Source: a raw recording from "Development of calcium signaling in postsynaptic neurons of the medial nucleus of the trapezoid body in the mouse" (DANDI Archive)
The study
The medial nucleus of the trapezoid body (MNTB) is an auditory brainstem relay of glycinergic neurons, each driven by a giant glutamatergic synapse, the calyx of Held. The authors image calcium in MNTB neurons in brainstem slices from mice aged one day to three weeks, spanning hearing onset at about day 12, while giving transmitter receptor agonists or trains of electrical stimuli.

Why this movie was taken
It is one of many recordings made to compare ages and stimuli, not chosen for what it shows, and may be uneventful. The slice is from a postnatal day 7 mouse, sex not recorded, given electrical trains (the attached analysis lists 10, 50 and 100 Hz); stimulus times are not stored. Widefield fluorescence of GCaMP, brighter when calcium rises. Left: fluorescence, not corrected for bleaching. Right: dF/F against each pixel's running 40 s median, linear trend removed; dark grey is no change, black -4.9%, white +14.6%. Slow or sustained changes are suppressed there; paired light and dark edges suggest movement, and bands or uniform shifts may be optical. The clip runs 0 to 298.4 s in 150 frames, about 2 s apart (every second raw frame, pixels binned 4x4). Motion is not corrected. Scale not recorded; the view may be rotated or mirrored.

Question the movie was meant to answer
Does calcium in MNTB cells at this age change during trains of electrical stimuli, and if so, where and when?

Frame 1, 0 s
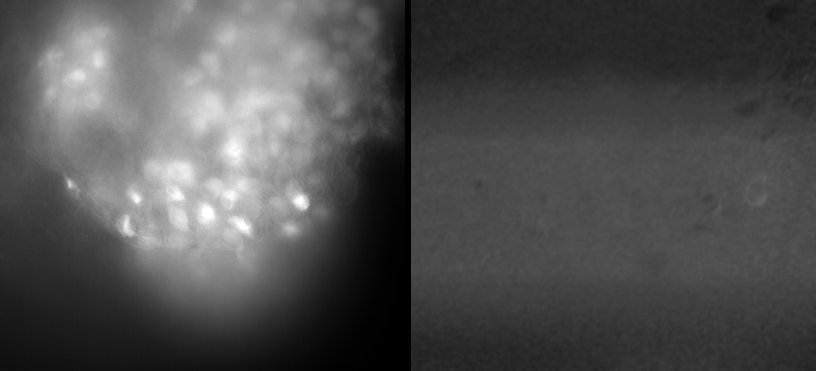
The MNTB neurons in this slice are the postsynaptic half of a fast auditory relay: many round, closely packed GCaMP-filled cell bodies form one main group, with a smaller cluster beside it. In other work, most mouse principal neurons have one dominant calyx of Held by about postnatal day 6, although extra inputs were still common at day 8 (PMC6722190); at day 7 the calyx is still maturing and several days short of hearing onset. Firing of the calyx releases glutamate onto AMPA and NMDA receptors. The resulting depolarization and spikes open voltage-gated calcium channels, and pumps, exchangers and stores then clear the calcium. Trains at 10 to 100 Hz test whether entry outruns clearance, so that calcium builds up in the soma, and which cells have a driven input.

At the start the neurons appear to be at rest. No cell body stands out as a filled bright spot in dF/F, and the broad bands crossing both tissue and empty background are optical, not network activity. A few cells near the edge of the tissue have much brighter raw fluorescence, which could mean strong expression, sharper focus, or high resting calcium in neurons injured by slicing; one frame cannot separate these. The faint crescents and dark patches toward one flank could come from slow tissue drift, or from cells that are dimmer now than their running baseline; one frame cannot separate these either.

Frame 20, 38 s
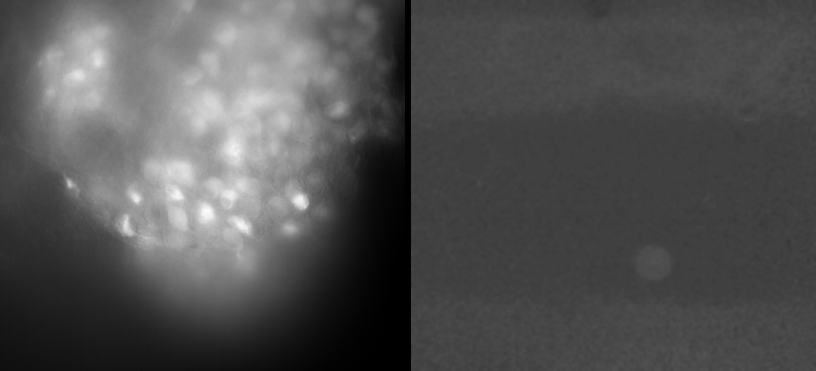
The MNTB neurons stay quiet as a population: no set of cell bodies brightens together, as a train recruiting many calyces would be expected to make them do. Either no effective train arrived, or any calcium entry was too small, or cleared too quickly, to show at these times.

One neuron on the outer flank gains raw fluorescence from about 20 to 38 s, by nearly a tenth relative to its surroundings, while its neighbours slowly fade. Its dF/F goes from a dark patch to only a faint rim because the running baseline climbs with it, so the raw signal is the better guide and I revise the movement-only reading. Slow calcium loading, perhaps in a stressed cell, is plausible. The slice drifts only slightly over these seconds, but local swelling or a change of focus in this one cell cannot be excluded.

A blurred round body just beyond the sharp cells at the tissue tip gains raw fluorescence over the same seconds, its dF/F going from dark, through a ring, to a weakly bright disc by 38 s. It behaves like another neuron slowly loading calcium, though something drifting into focus could look similar. Two distant cells rising over about 20 s while those between stay quiet argues against a shared synaptic response.

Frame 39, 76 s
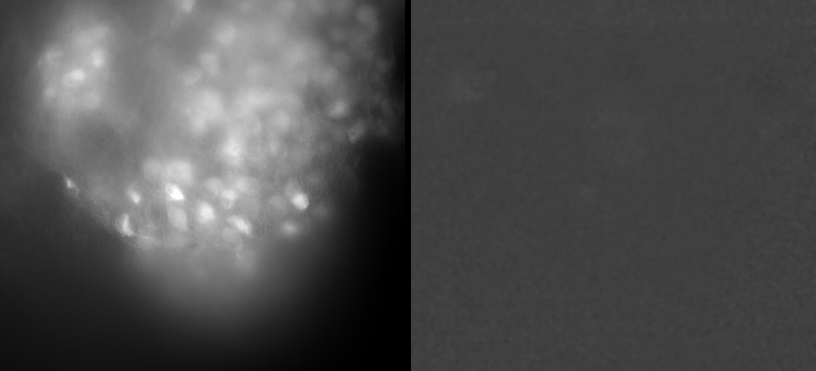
The MNTB still shows no network response: at no sampled time do many cell bodies brighten together, so nothing here looks like a train driving many calyces. Instead, single neurons change at their own pace. One sharply focused neuron near the tissue tip gains raw fluorescence between about 46 and 64 s and stays brighter to 76 s, while its neighbours barely change and it does not visibly move. Slow, maintained calcium loading is therefore plausible, perhaps a stressed cell whose entry outpaces extrusion, though local swelling or a small focus shift remains possible.

The tip neuron's dF/F passes from a dark ring to a weak bright spot, which a running median can produce from a slow sustained rise. The flank neuron and the round body beyond the tip both keep most of their earlier raw gain through 76 s, even though the latter's dF/F disc fades by 50 s. That fading is the baseline catching up, not calcium being cleared. The smaller cluster's faint dark-to-light drift is too blurred to assign to cells.

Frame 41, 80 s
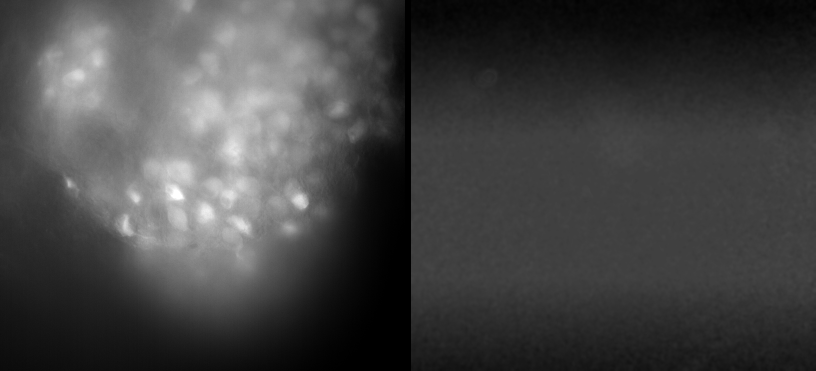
The MNTB neurons remain at rest as a population, with no cell bodies lighting up together and so no sign of calcium entry driven by many calyces. The strong darkening at 80 s is not falling calcium: it crosses neurons and empty background alike in straight bands, so it is optical, and it could hide small responses in the cells beneath it.

The tip neuron keeps its raised raw fluorescence while its weak dF/F spot fades by 78 to 80 s. That is what the running median should do once a cell settles at a new level, so it supports a maintained rise rather than calcium being cleared, without ruling out a focus change.

Deep in the main group, a very faint, diffuse brightening persists from 76 to 80 s. It could be slight calcium gain in blurred neurons or neuropil, but it is too weak to call a response. One cell in the smaller cluster shows only a faint rounded outline at 80 s.

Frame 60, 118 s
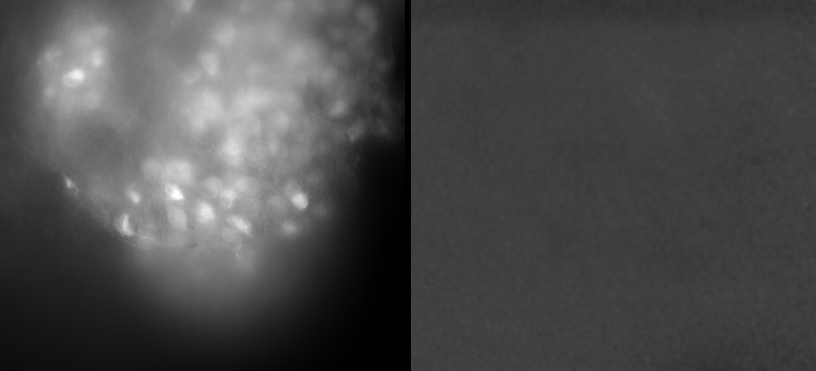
One neuron in the smaller cluster raises its GCaMP signal on its own, while the rest of the MNTB stays quiet. The faint outline I played down at 80 s was the start of this: the cell body becomes a clear dF/F disc at 86 s, shrinks to a weaker spot by 92 s and is nearly gone by 100 s. Its raw fluorescence nevertheless stays higher through 118 s, so the fading probably reflects the running median catching up rather than calcium being cleared.

This repeats the tip neuron's pattern in a distant cell, which makes slow, cell-by-cell calcium loading more likely than a shared focus shift, though a local one remains possible. Entry through leaky or depolarized membranes, or weakened extrusion, could cause it. A calyx-driven train should instead rise quickly and recover after it ends.

Two blurred spots, deep in the main group and near its outer flank, are faintly bright at 100 s and then fade, too weak to call responses. The bands at 86 and 106 s are optical.

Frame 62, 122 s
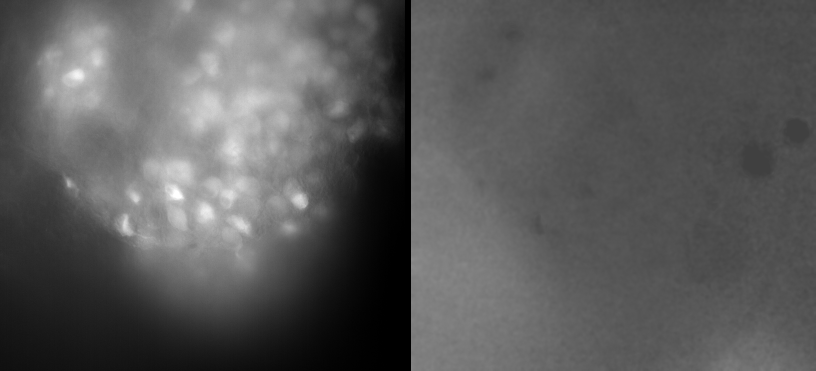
The whole field brightens slightly from 120 s, including the MNTB tissue: raw fluorescence rises by about 1 to 2% in the main group and the smaller cluster, and by a similar or larger absolute amount beyond the tissue on the cluster's side. No cell body rises more than its surroundings, so this is not a clear response of individual neurons.

Two sources fit. Added light could do it. So could a weak calcium rise in GCaMP-filled tissue that is out of focus or out of view, its fluorescence scattered across the field. In a second recording from this animal, a weak rise and a small tissue shift also fall at about 120 to 122 s, which makes a scheduled, weakly effective train worth considering, but the stimulus times are unknown. The brightest cells look slightly dark in dF/F because the same extra light is a smaller fraction of their signal; they are not losing calcium.

Two round dark patches at the outer flank appear together by 120 s. Raw fluorescence there is not falling, and in one it is already climbing. A slow rise looks dark at first against a running baseline, so these are more likely cells starting to load calcium than cells clearing it.

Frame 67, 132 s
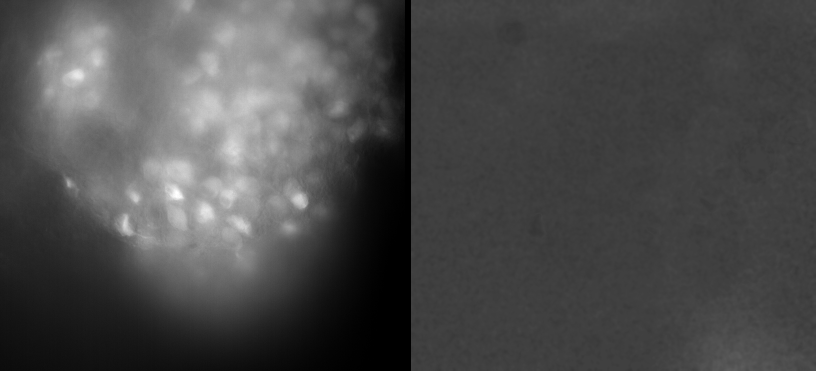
The small field-wide gain ends between 124 and 126 s, and the MNTB tissue falls with it: the main group and the smaller cluster lose most of their extra raw fluorescence in the same 2 s as the space beyond the tissue. A shared fall does not separate added light from scattered GCaMP fluorescence, and because no soma had exceeded its surroundings, no particular neuron can be said to have responded and recovered. Afterwards the population is at rest through 132 s.

Single cells keep changing. The two dark outer-flank patches fade, one through a faint ring, and are nearly gone in dF/F by 130 s, while raw fluorescence in both climbs. That is the course of slow calcium gain overtaking its running baseline, not of passing material. A blurred neuron in the smaller cluster and one cell at the slice edge look faintly dark at 130 to 132 s, yet their raw signal is also creeping up relative to their neighbours. Their darkness is therefore probably the same effect rather than calcium loss, although slow swelling or local focus changes could contribute.

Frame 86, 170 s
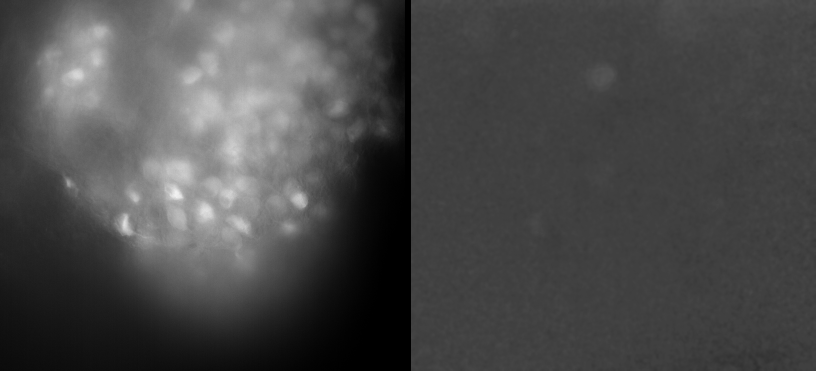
Several more MNTB neurons raise their GCaMP signal on their own schedules, while the population shows no shared response of the kind expected if a train drove many calyces. In the smaller cluster, the blurred neuron that was creeping up at 132 s becomes a dF/F disc from 144 s, is clearest around 152 to 158 s and is nearly gone by 164 s. On the main group's side facing that cluster, a second neuron is dark at 138 to 144 s, then forms a disc and ring from 158 to 170 s. On the outer flank, the two patches that had been dark at 120 s turn into weak light discs by about 144 to 154 s. One slice-edge cell gains more gradually.

All of these are brighter in raw fluorescence at 170 s than at 132 s, so slow, maintained calcium loading remains plausible, though swelling or local focus shifts could contribute. The slice barely drifts over this interval, which argues against tissue movement as the cause. The cells between them stay quiet, so there is no evidence of a spreading wave. The 164 s bands are optical.

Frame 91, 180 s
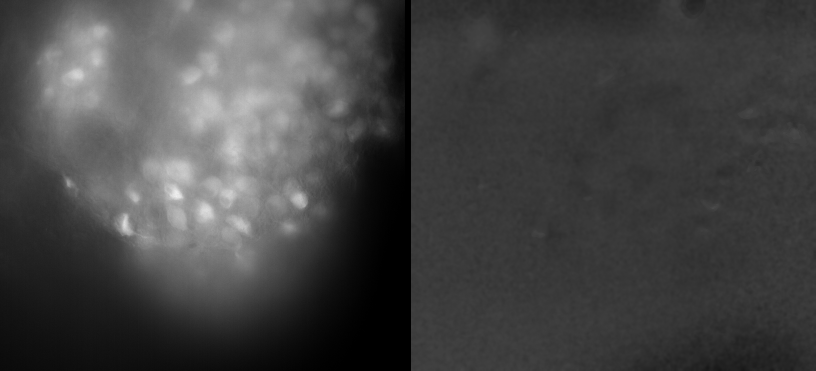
The MNTB neurons still show no shared calcium rise through 180 s, and the slice itself is still. From 178 s, thin bright crescents mark the tip-facing edges of several sharply focused cells, on the outer flank and along the slice edge, with faint darkening elsewhere. Yet the cells hold their positions from 170 to 180 s to within a small fraction of a cell width. The crescents are therefore not present movement. They come from the running baseline, which mixes frames from about 20 s on either side and can show an edge where no cell has moved yet. They are not calcium entering those somata either.

The neuron facing the smaller cluster loses its dF/F disc between 170 and 180 s while staying bright in raw fluorescence, again more like a maintained level than cleared calcium. A blurred patch in the smaller cluster is faintly brighter by 178 to 180 s, and a small round dark spot appears deep in the main group; a slow rise there would look dark at first, so it need not be a fall. The 176 s bands are optical.

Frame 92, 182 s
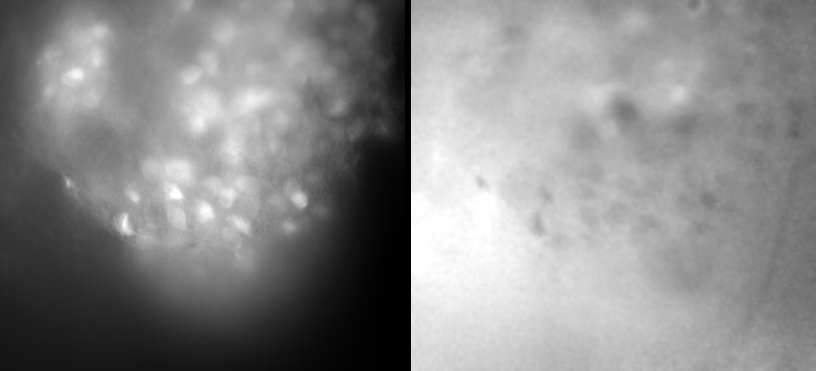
The MNTB brightens as a whole within 2 s, and several neurons deep in the main group rise further still. Raw fluorescence increases by about a tenth across the main group and the smaller cluster, and two mid-group patches gain roughly half as much again as the tissue around them. This abrupt, shared onset, unlike the earlier slow single-cell changes, is what a train driving many calyces should produce, with calcium probably entering through voltage-gated channels and NMDA receptors. The stimulus time is not recorded, but a second recording from this animal brightens at 180 s too.

The haze is largest in absolute terms over the tissue and follows its outline. It looks strongest beyond the tissue in dF/F only because the starting signal there is low. It is therefore probably mostly GCaMP fluorescence, scattered from responding neurons out of focus, although some added light cannot be excluded. The slice has hardly moved at this point, so movement does not explain the jump.

The sharp slice-edge and tip neurons look dark only relative to this haze. They gain about as much as their surroundings, so they are not losing calcium, but they show no response of their own that can be separated from it. They may be injured, disconnected or already calcium-loaded.

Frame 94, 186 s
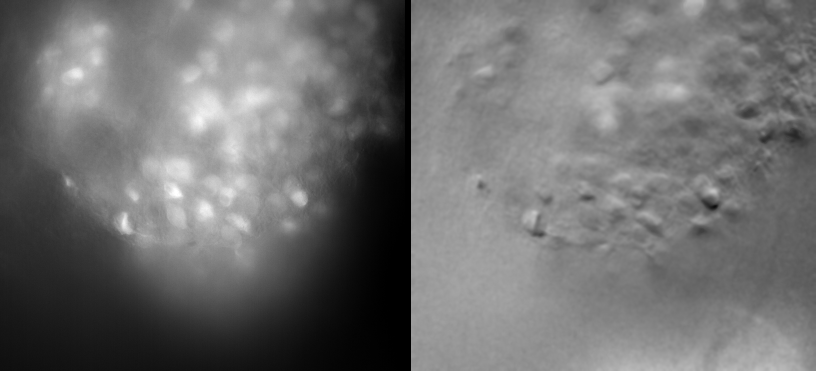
The tissue-wide GCaMP signal is already falling by 186 s, while several deep MNTB neurons hold their extra signal. About 60 to 65% of the rise remains in the tip cells and smaller cluster. Over the same seconds, patches in the middle of the main group and one at the far edge of the view stay well above their surroundings, as expected if these somata took in more calcium or clear it more slowly. Two other deep cells had flashed above the haze at 184 s and have already lost much of that excess, so recovery differs from cell to cell.

From 184 s the slice also moves. The sharp neurons along the slice edge, tip and outer flank shift away from the tip by a little under a tenth of a cell width, reaching their furthest point at 186 s, and this gives them light edges away from the tip and dark edges toward it. The fluorescence rose before most of this shift, so the movement did not cause it. It may instead follow the stimulation, through swelling of active tissue or disturbance at the electrode; nothing here separates these. An axial component could still exaggerate the blurred deep cells.

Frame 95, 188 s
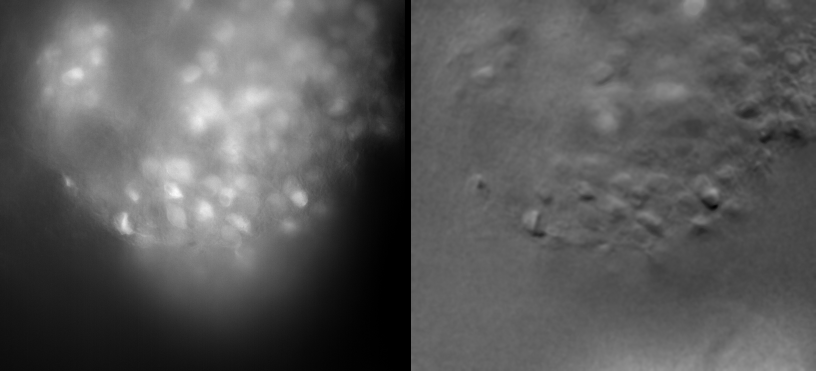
The MNTB tissue as a whole is losing its extra GCaMP signal, as expected if calcium is being cleared after a brief burst of entry. By 188 s about a third of the peak rise remains, so the fall took roughly 5 s to pass half. Main group, smaller cluster and the haze beyond the tissue decline together, which fits one fluorescence signal decaying, slowed by calcium extrusion and by GCaMP itself. A fading light source is not excluded by the shared fall alone.

The deep neurons do not all follow. The mid-group patches and the cell at the far edge of the view keep nearly all of their signal above the surroundings, so their apparent weakening is the background falling under them. Two other deep cells that flashed at 184 s are almost back to their surroundings. Unequal calcium loads, or pumps and exchangers working at different rates, could separate these groups.

The sharp cells have begun to slide back only slightly from their furthest point, so movement does not account for the decay.

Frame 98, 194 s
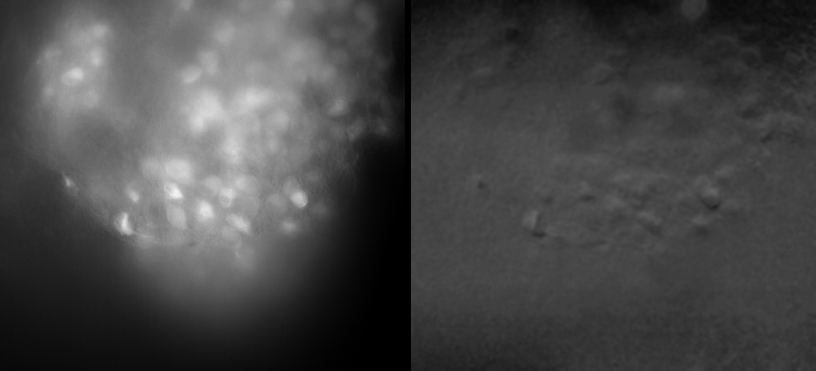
The MNTB neurons separate into those that clear their signal and those that keep it. By 194 s most of the tissue has nearly returned to its level before the rise, while the two mid-group patches and the cell at the far edge of the view stay raised in raw fluorescence. Their excess over the surroundings slips only partly between 188 and 194 s, so the fading of one patch from dF/F by 192 s exaggerates its recovery: the running baseline is catching up with a maintained level. Brief calcium entry that most cells extrude, but a few cannot, would explain this; a lasting change of focus in those blurred cells is the main alternative.

The movement edges on the slice-edge, tip and flank cells weaken over the same seconds because the slice is sliding back. It has recovered more than a third of its displacement by 194 s. The deep cells keep their signal during this return, which argues against the lateral shift as its source.

The extra darkening at 194 s crosses tissue and background, so it is optical rather than a population-wide calcium fall.

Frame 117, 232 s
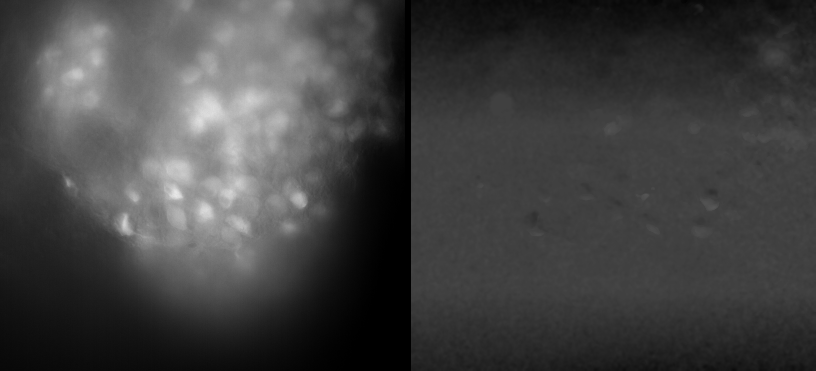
The MNTB shows no new shared rise from 194 to 232 s, but the deep neurons that brightened abruptly have not recovered. The main mid-group patch and the cell at the far edge of the view stay well above their level before the rise, and parts of the mid-group patch climb further until about 220 s. A neighbouring deep neuron that had hardly reacted gains steadily through the interval. Sustained calcium loading after strong entry fits this, perhaps in cells whose extrusion has failed. The gain grows while the slice returns almost to its earlier position by about 230 s, so lateral displacement does not explain it, although axial refocusing could contribute.

The movement edges on the sharp cells vanish by 200 to 206 s as the tissue slides back. Thin tip-facing edges reappear by about 228 to 232 s although the cells are then holding still, so those are an effect of the running baseline.

A broad, mottled patch on the outer flank emerges faintly at 220 s and is clearer at 226 and 232 s; it spans more than one soma and cannot be assigned to cells. A faint disc on the tip-facing side of the smaller cluster at 232 s matches a real slow gain there in raw fluorescence. The broad bands are optical.

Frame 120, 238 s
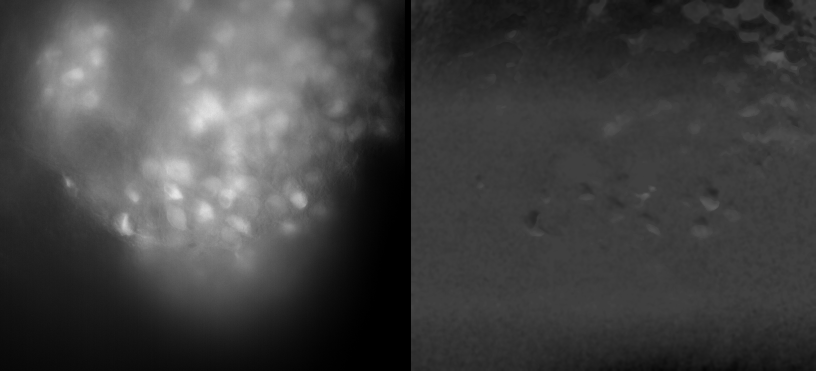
The MNTB neurons show no shared calcium rise between 232 and 238 s, and the slice is not moving. Sharp cells at the tip and along the slice edge steadily strengthen their paired edges, light on the tip-facing side and dark behind, yet their positions do not change measurably and their somata barely change in raw fluorescence. The edges therefore come from the running baseline, as they did at 178 to 180 s, and carry no news about calcium or present movement.

In the raw signal, the mid-group neurons that stayed bright remain so. The neuron on the tip-facing side of the smaller cluster keeps gaining, although its dF/F disc has gone by 234 s; slow calcium loading in that one cell is plausible. The faint spots in the main group persist as weak patches, joined by an elongated one at 236 s.

The outer-flank patch breaks into angular fragments that spread along the far edge of the view by 238 s. These do not follow cell outlines in the raw image, so they are better read as a product of the running baseline than as many neurons responding.

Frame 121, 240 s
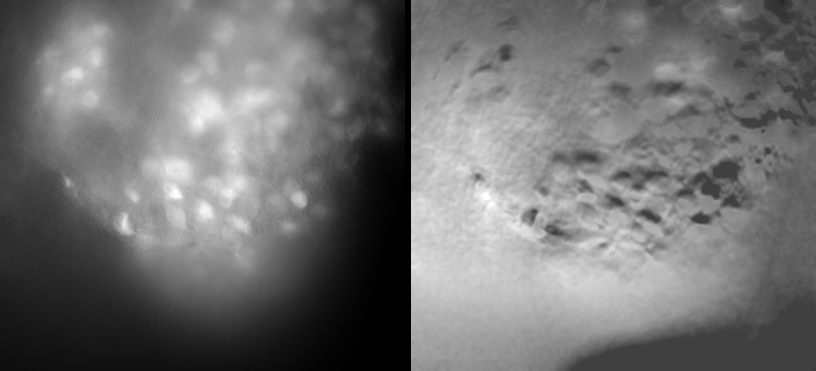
The MNTB brightens abruptly as a whole between 238 and 240 s, a second shared rise about a minute after the last. In raw fluorescence the gain is largest in the tissue, first toward the tip and slice edge, and much smaller beyond the tissue. Cells at the far edge and in the middle of the main group already exceed their surroundings by a clear margin. Calcium entry through calyx-driven spikes would act this fast and this widely, with out-of-focus neurons adding the haze.

Its timing matters. Field-wide rises have begun near 120, 182 and 240 s, roughly once a minute, the first far weaker than the other two. A second recording from this animal brightens strongly at 180 and 240 s as well. A programmed series of trains explains that coincidence better than a chance lamp or bath disturbance, although the stimulus record itself is missing.

The sharp tip and slice-edge cells look dark only because they gain no more than the haze around them. Their light tip-facing edges are left over from the running baseline: the slice has only begun to move, and it is moving away from the tip.

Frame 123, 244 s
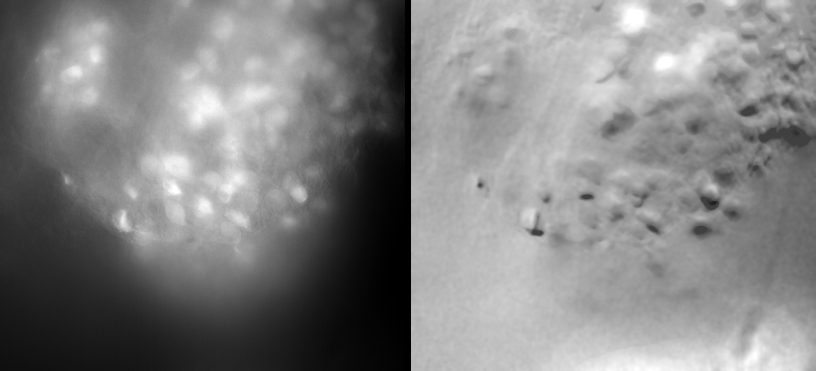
Deep MNTB neurons reach the strongest rise of this episode at 242 to 244 s, probably from real calcium entry. One lies at the far edge of the view and two or three in the middle of the main group; with tissue movement accounted for, each gains well above the surrounding haze. The far-edge cell and one of the mid-group cells also flashed at 184 s, so the same somata respond twice, this time more than one and a half times as strongly. A stronger or faster train would do that. A neuron in the smaller cluster and one near the outer flank also start to climb.

The slice meanwhile jumps away from the tip by about a quarter of a cell width, three times further than at 186 s, which swaps the edges on the sharp cells. This makes a neighbouring mid-group disc look weaker at 244 s although its own signal has not fallen. The deep cells were already bright at 240 s, before most of the jump, so lateral displacement did not create them. The jump may itself follow the stimulation, through tissue swelling or the electrode. The sharp patch of light beyond the tissue cannot be assigned to cells.

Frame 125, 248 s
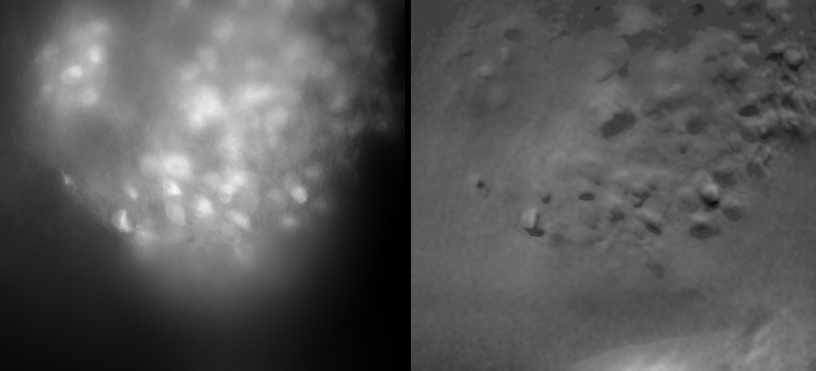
Some of the deep MNTB neurons now fade together, as expected if they are clearing calcium after a brief burst of entry. The far-edge cell and the mid-group cell that both flashed at 184 s lose about two thirds of their signal above the surroundings by 248 s. The haze over the tissue falls by half or more in the same time. A decline over about 4 s is plausible for extrusion by pumps and exchangers, slowed by GCaMP's own decay, and it repeats the time course seen after 182 s.

Other cells do not recover. Another mid-group neuron, one in the smaller cluster and one near the outer flank keep their full gain through 248 s, or are still climbing. Entry that outruns extrusion in those cells would explain this, though so large a shift of the slice could also have changed their focus.

The sharp slice-edge, tip and flank cells stay near their displaced position, so a return of the slice did not erase the fading discs. Without a stimulus time the train cannot be confirmed as the cause. The sharply bounded bright patch beyond the tissue lingers and is probably optical or drifting material.

